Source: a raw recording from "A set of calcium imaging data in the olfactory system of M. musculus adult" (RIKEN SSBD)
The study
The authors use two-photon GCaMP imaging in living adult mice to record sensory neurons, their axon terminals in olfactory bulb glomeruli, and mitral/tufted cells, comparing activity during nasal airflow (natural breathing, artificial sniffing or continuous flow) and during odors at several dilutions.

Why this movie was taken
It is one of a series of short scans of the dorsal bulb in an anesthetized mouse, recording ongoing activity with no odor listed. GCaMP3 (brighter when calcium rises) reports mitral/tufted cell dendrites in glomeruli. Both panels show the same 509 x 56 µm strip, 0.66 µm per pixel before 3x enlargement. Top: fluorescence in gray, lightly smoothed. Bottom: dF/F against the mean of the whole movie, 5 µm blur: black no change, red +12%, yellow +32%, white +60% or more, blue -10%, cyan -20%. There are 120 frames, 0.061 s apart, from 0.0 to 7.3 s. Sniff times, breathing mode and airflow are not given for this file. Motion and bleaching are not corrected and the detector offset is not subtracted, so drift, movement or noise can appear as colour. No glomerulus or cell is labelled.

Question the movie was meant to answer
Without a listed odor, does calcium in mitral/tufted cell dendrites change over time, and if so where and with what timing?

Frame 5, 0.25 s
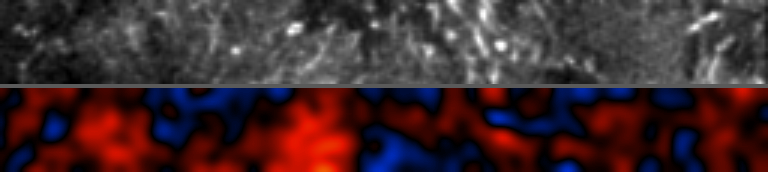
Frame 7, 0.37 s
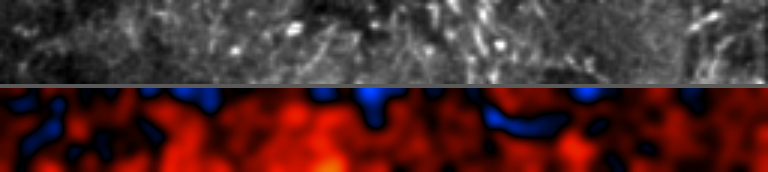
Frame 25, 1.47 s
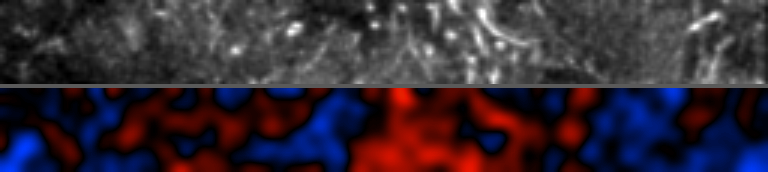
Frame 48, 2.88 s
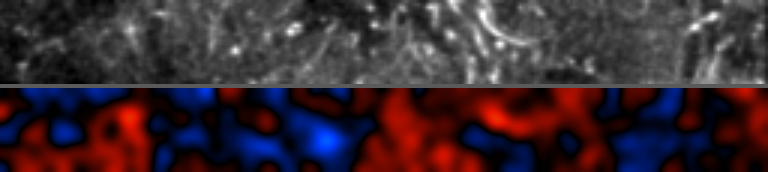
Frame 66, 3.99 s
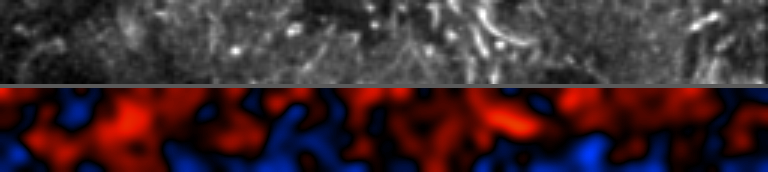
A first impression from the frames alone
One dendrite-like branch brightens as a whole, stays bright for over 3 s, then disappears as a whole. Seen: the grey panel shows no clear arc at first. It emerges from about 0.6-1.0 s, is sharp from 1.66 to 4.36 s, and is gone by about 4.9 s, while the stem and puncta beside it stay sharp and in place. The dF/F there goes from below to above to below the movie mean. Inference: a plateau-like calcium rise limited to one branch is possible, and it would be unusual without odor and on this time scale. A slow, local change in depth that brings one flat-lying branch into focus is at least as plausible. The simultaneous onset along some 30 µm does not decide between them.

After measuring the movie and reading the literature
One nerve branch glows alone for four seconds
In the olfactory bulb of an anesthetized mouse with no listed odor, one thin nerve branch and a nearby patch that may be its twigs brightened together once, for about 3.7 seconds, while nearly all other structures did not, most likely because one cell was spontaneously active, although a small change of focus is not excluded.

Mitral and tufted cells send dendrites into olfactory bulb glomeruli and can fire without odor. In this strip one curved process brightens near 1.0 s, stays bright, and fades near 4.6 s. This is one event, in one process, in one of three strips. The decisive tests of cause, a structural marker, a z-stack or a spike recording, cannot be run on this file.

What is seen is solid. The process nearly doubles in display brightness and later loses half of it, stays above half-maximum for 3.7 s, and starts and ends together along about 50 µm. Frames are single planes with no projection; few pixels saturate, none repeat, and sideways movement is under 0.2 µm. The gray images show the event directly, so the dF/F calculation did not create it, though the blue before and after is only the effect of dividing by the movie mean.

The main question is calcium or focus. Of 89 other bright structures in the strip, four changed by more than 10% at both onset and end, in either direction; time-shifted controls gave one to seven. One of the four lies on the arc's own path. A mottled patch tens of µm away rose 15% and fell 14% with the arc, while areas on both sides did not, so the change is not limited to one branch. The patch may be part of the same cell's tuft; the link is faint and belonging is inferred.

Several results point the other way. The constant width is a weak test, because a threefold loss from defocus might widen the profile by only 0.03-0.18 µm. Several close neighbours dipped about 10% at onset and partly recovered at the end. Two other structures ran opposite to the arc. The decay, 0.28 s, is quick for an isolated event. With one detector, 0 of 72 and 0 of 30 structures in the other two strips varied as strongly. I therefore put calcium in one neuron at about 78% and a local focus change at about 15%.

Surrounding glomerular signal did not follow the arc. A spontaneous burst is the simplest cause, but cell type and spiking are untested. The nearest work opened reports spontaneous mitral bursts, asynchronous between adjacent cells, in anesthetized rats (PMC4254087), typically over 100 s long. What is left as new is a single, shorter, optical example in a dendrite. The source paper was not found.

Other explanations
1. Local change in depth bringing one flat process into focus: about 15%. For: points a-c above; no structural control. Against: no excess of co-changing structures (4 of 89, controls 1-7); patch coupled to the arc; shifts below 0.2 µm; sharpness on both sides nearly constant. Rigid sideways shift is excluded as the cause (removes about 4% of squared change).

2. Dendrite-only plateau without the soma: about 6%. Not excluded, as the soma is out of view. Against: the probable tuft patch changes too, so it is not limited to the arc.

3. Glomerular or breathing response: under 2%. Surrounding shell r = 0.20; left and mid glomeruli 0.04 and 0.08. A 2.85 Hz ripple is present in the arc too, but does not explain the plateau.

4. Display, averaging or noise: under 1%. Single-plane frames, no projection; the event is in the gray panel, independent of the dF/F baseline; residuals show no positive frame-to-frame correlation (-0.04), so temporal averaging is unlikely. The blue before and after is made by dividing by the whole-movie mean, and is not a real decrease.

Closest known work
Nearest: PMC4254087 (Leng 2014; passages opened). Mitral cells in urethane-anesthetized rats fire spontaneous bursts, asynchronous even between adjacent cells. Same: one cell at a time, no odor needed. Differs: spikes, rat, bursts typically over 100 s. Left as new: only an optical example in a dendrite and probable tuft, at 3.7 s.

PMC8982644 (passages opened): spontaneous spike clusters of variable duration in rat slices; no in vivo imaging.

PMC3166066 (passages opened): spontaneous bulb firing persists after olfactory nerve block in rats; no imaging.

PMC3610170 (passages opened): mitral/tufted calcium imaging, odor-evoked, lateral dendrites as the likely source of diffuse signals; not a lone spontaneous branch.

PMC6597857 (passages opened): inhalation-linked and ongoing calcium signals; no single-branch plateau in the passages read.

PMC3578271 (passages opened): no spontaneous transients in whole glomerular neuropil except with deep breaths; counts mildly against common large events, but single processes were not resolved.

PMC3778317 (opening of abstract only): evoked rises in spontaneous firing lasting 2-35 s.

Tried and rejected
Constant width as proof against defocus: dropped, low power. A check arc core and its r values: mis-centred, replaced by a check. '2 of 2 other strips' as repeats: withdrawn, 0 of 2 by the common detector. '85 µm' extent: narrowed. Travelling front: not resolved. Far-field correlation: real 99.5th percentile 0.47 against 0.23-0.45 for shifted controls, slightly higher, not decisive. Principal components outside the arc correlate up to -0.55 with it, possibly slow drift; not decisive. Blob at x293 as inhibition: one event with overlapping drift, no claim. Locating the strip in the full field failed.

